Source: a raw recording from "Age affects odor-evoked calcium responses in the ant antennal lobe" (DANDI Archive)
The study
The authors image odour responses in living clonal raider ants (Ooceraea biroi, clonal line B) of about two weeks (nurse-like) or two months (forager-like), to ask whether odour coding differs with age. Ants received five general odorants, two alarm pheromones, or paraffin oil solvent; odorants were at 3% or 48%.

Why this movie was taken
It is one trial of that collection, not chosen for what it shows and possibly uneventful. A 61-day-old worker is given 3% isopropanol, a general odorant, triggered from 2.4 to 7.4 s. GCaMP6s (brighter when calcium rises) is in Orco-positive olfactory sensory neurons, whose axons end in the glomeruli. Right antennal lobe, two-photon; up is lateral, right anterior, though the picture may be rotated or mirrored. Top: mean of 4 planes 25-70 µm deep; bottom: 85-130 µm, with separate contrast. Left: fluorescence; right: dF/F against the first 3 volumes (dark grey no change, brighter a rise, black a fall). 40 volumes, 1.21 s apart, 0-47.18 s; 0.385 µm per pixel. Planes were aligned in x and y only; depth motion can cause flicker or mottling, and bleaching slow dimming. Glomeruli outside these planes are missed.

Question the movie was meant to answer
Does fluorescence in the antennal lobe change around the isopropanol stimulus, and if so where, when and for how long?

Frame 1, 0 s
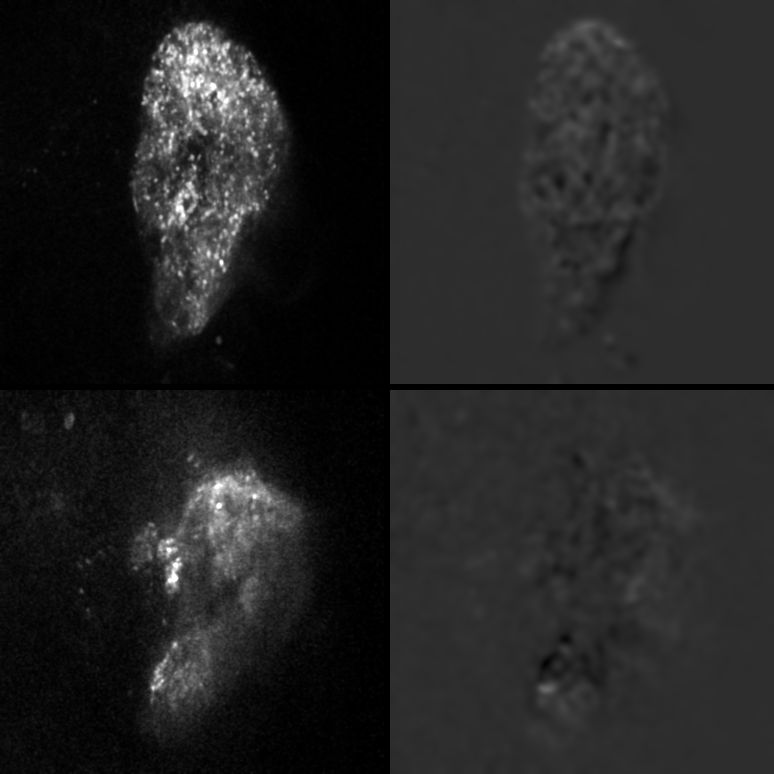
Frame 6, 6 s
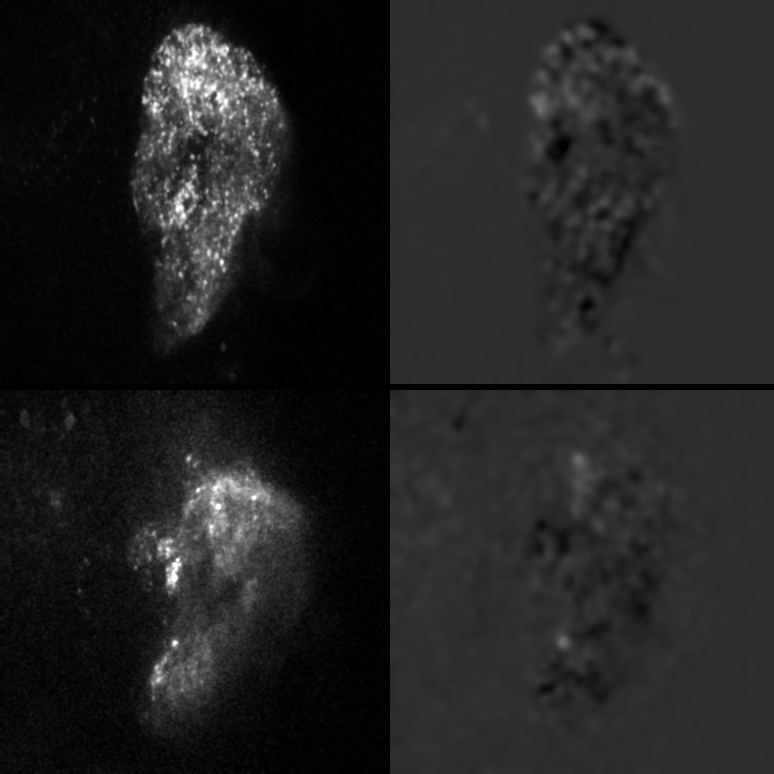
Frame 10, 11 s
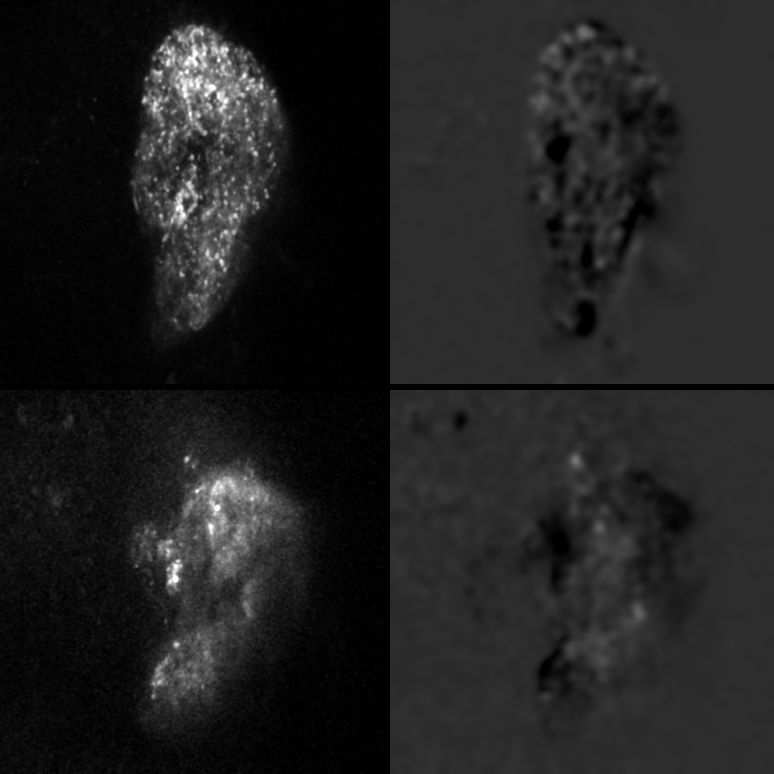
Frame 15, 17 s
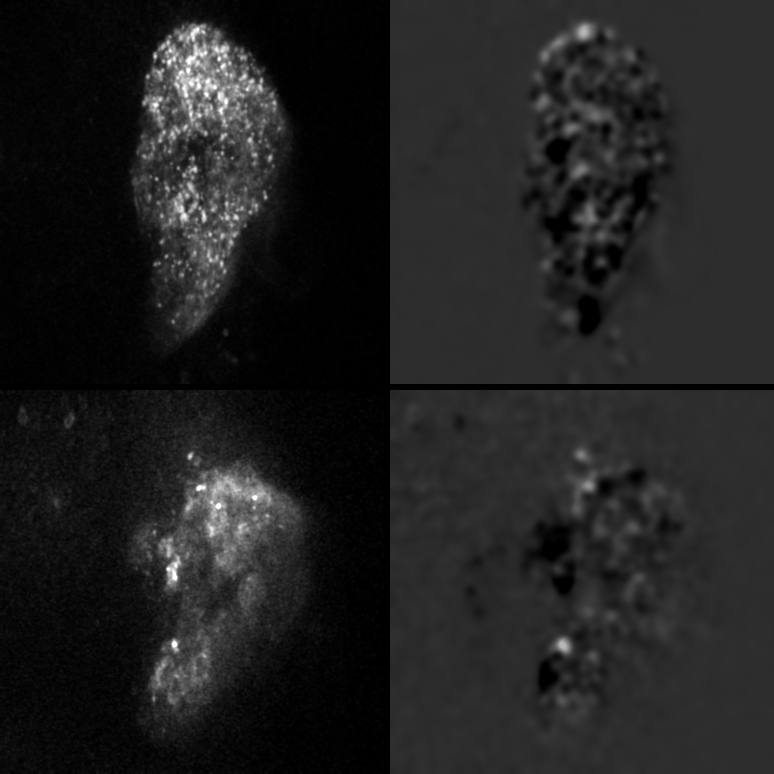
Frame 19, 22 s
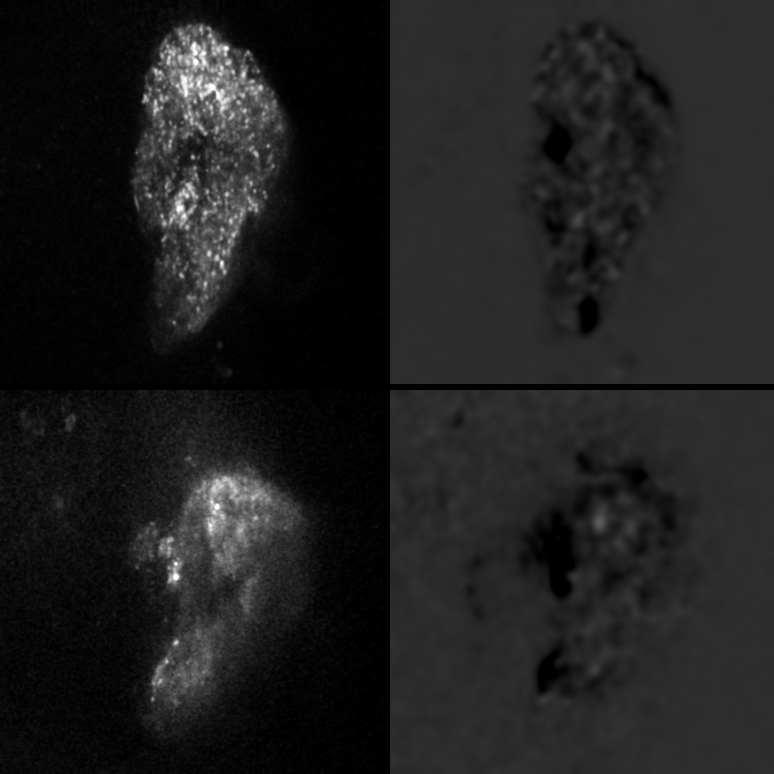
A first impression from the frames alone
One glomerulus-sized patch of terminals starts bright and loses nearly half its signal without recovering. Frames: the patch is bright at 0 s, visibly dark in dF/F by 6-7 s, about 40-45% down from 11-16 s, and still down at 47 s. At 22 s, when most superficial mottling flattens, it stands out as a compact loss, so depth alone does not explain it. Established: many sensory neurons fire without odour, and terminal GCaMP6s can report that resting calcium. Inference: these terminals may begin the trial in a raised state (spontaneous firing, residue of an earlier stimulus, or excitation by scan onset or airflow) and relax, or be inhibited. The earlier notes measured about 14% loss by 2.4 s and a similar fall with 3-hexanone in this ant and with solvent in another, which argues against an isopropanol-specific effect.

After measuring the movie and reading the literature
One glomerulus-sized patch starts some trials bright, then fades
In a living ant's smell centre, one spot about the size of a single smell-processing unit began two of three recordings about 50% brighter than its surroundings and faded over several seconds, while in another ant given only solvent a similar spot faded the same way and once lit up again with no stimulus.

The decisive tests could not be run here: single planes, a calcium-insensitive label, trial order and trials without a stimulus. The cause of what follows is therefore untested.

The first reader's patch is real. A compact area about 9 µm across near the posterolateral edge begins at 1.06 of its own baseline and reaches about 0.60 by 13-17 s, while the ring around it does not dim over that time. Its time constant is 4.0±0.7 s. It is the largest local loss in the lobe, about 5 robust standard deviations out, once the search mask includes it. The surrounding texture matches at r=0.94-0.97 while the patch dims, and the pattern inside it persists.

It starts high in two of three trials of this ant. With 3-hexanone the same site starts about 50% above its surround and relaxes with a time constant of 5.3±0.9 s. In another isopropanol trial it starts near the level where the others end and stays nearly flat. Isopropanol is neither necessary nor sufficient, and a one-way loss such as bleaching cannot give two high starts that each ended low.

In one of three other ants, given solvent, the strongest local loss has the same course (1.56 to 1.05). At about 33 s that patch brightens once, from about 1.02 to 1.45, and decays, in a lobe whose texture is stable. This is the only unprompted event: one in five testable movies, none in the main ant. That it is spontaneous firing, or the same glomerulus, is inferred.

Some measurements go against the reading. Each panel averages four planes, so a shift in one plane could be missed. In the flat trial, depth motion alone raised the patch/ring ratio to 1.48. The second volume of the main movie is depth-shifted, so the fall's onset is uncertain. The solvent lobe has two other strong losses without a matching event. Averaging or depth motion could have produced a fall like this one, but less easily its return to the same site in two trials or the reversible event in a stable lobe.

The best reading is a raised, relaxing calcium state in one glomerulus-sized unit. Spontaneous bursts, an event at trial start, carry-over from the randomised odour sequence and suppression by the air switch all remain possible. The source text does not report it; with a baseline of frames 1-5 it would score as a negative response. Prolonged sensory-axon calcium in flies and spontaneous transients in pupae of this species are known. What is left is a small new case in adult terminals.

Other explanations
Depth drift or focus (about 15%). For: 4-plane means; large excursions, which raise the patch/ring ratio to 1.48 in rec_16038289; a local or single-plane shift could hide from ring texture. Against: surround and patch texture hold during the fall; absolute brightness does not return in the excursions; same site in two trials; reversible event in a stable lobe in the solvent ant.
Bleaching or photodamage (about 2%). Against: ring does not fall; two separate trials start high and end low; re-brightening in the solvent ant.
Isopropanol-evoked inhibition (about 3%). For: overlaps the stimulus. Against: absent in 1 of 2 isopropanol trials of this ant; seen with 3-hexanone and solvent; delayed-onset fit best at 1.2-1.8 s, before the 2.4 s trigger (AIC -182.9 against -175.5 at 2.4 s), though frame 2 is depth-shifted. A low start could hide inhibition in the flat trial.
Air/solvent-switch suppression of an already raised level (about 10%). For: delayed fits prefer 3.0 s (3-hexanone) and 4.2 s (solvent). Against: weak (AIC better by about 3); the main movie falls earlier.
Scan-onset excitation in every trial: 1 of 3 trials of this ant starts at the floor, so not in its simple form.
Carry-over from the previous odour (about 20%). For: randomised sequences, prolonged sensory-axon signals in flies. Not testable.

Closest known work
NEAREST OPENED: PMC5960692 (opened, passages): fly sensory axons carry prolonged calcium signals after odour offset; same cell type and compartment, but evoked. What is left as new: a raised starting state in one compact patch of adult ant terminals, present in 2 of 3 trials of one ant, with no known preceding stimulus.
PMC13733831 (opened; only about the abstract available): spontaneous GCaMP6s transients in clonal raider ant sensory neurons; same species and indicator, but pupae, not adult terminals. Nearest in subject.
PMC11265976 (opened, source): same preparation; odour responses, not starting states.
PMC5676773 (opened, passages): in flies, odours inhibit basal sensory-neuron activity; our fall is not odour-specific.
PMC3499765 (opened, passages): time course and polarity of fly sensory-neuron responses; antennal spikes, not glomerular calcium.
PMC2841603 (opened, passages): adult Camponotus, slow return to baseline and negative responses, but in projection neurons; cites Galán et al. 2006 (not opened) on spontaneous glomerular activity after odour.
PMC10299490 (opened, passages): bee glomeruli show functional links without odour; not an isolated glomerular event.

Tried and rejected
Odour-specific inhibition (same odour, same ant, no fall in the other trial). Bleaching (ring steady, two high starts that each ended low). Depth as the sole cause (texture-matched frames), with the caveat that single planes were unavailable. A first blind search that missed the patch because of its mask, corrected in a check. Late rises of patch/ring ratio at frames 33-39 as recovery: rejected, caused by the ring dimming. The ratio rise in rec_16038289 frames 21-23 as an event: rejected, texture is lost (r=0.36-0.61). rec_16044130 not usable (texture r mostly 0.2-0.5 after frame 3). rec_16034626: largest local loss only -0.14 (4.3-4.7 SD, small because that lobe is steady), no comparable patch. Preceding odour and trial order could not be recovered.

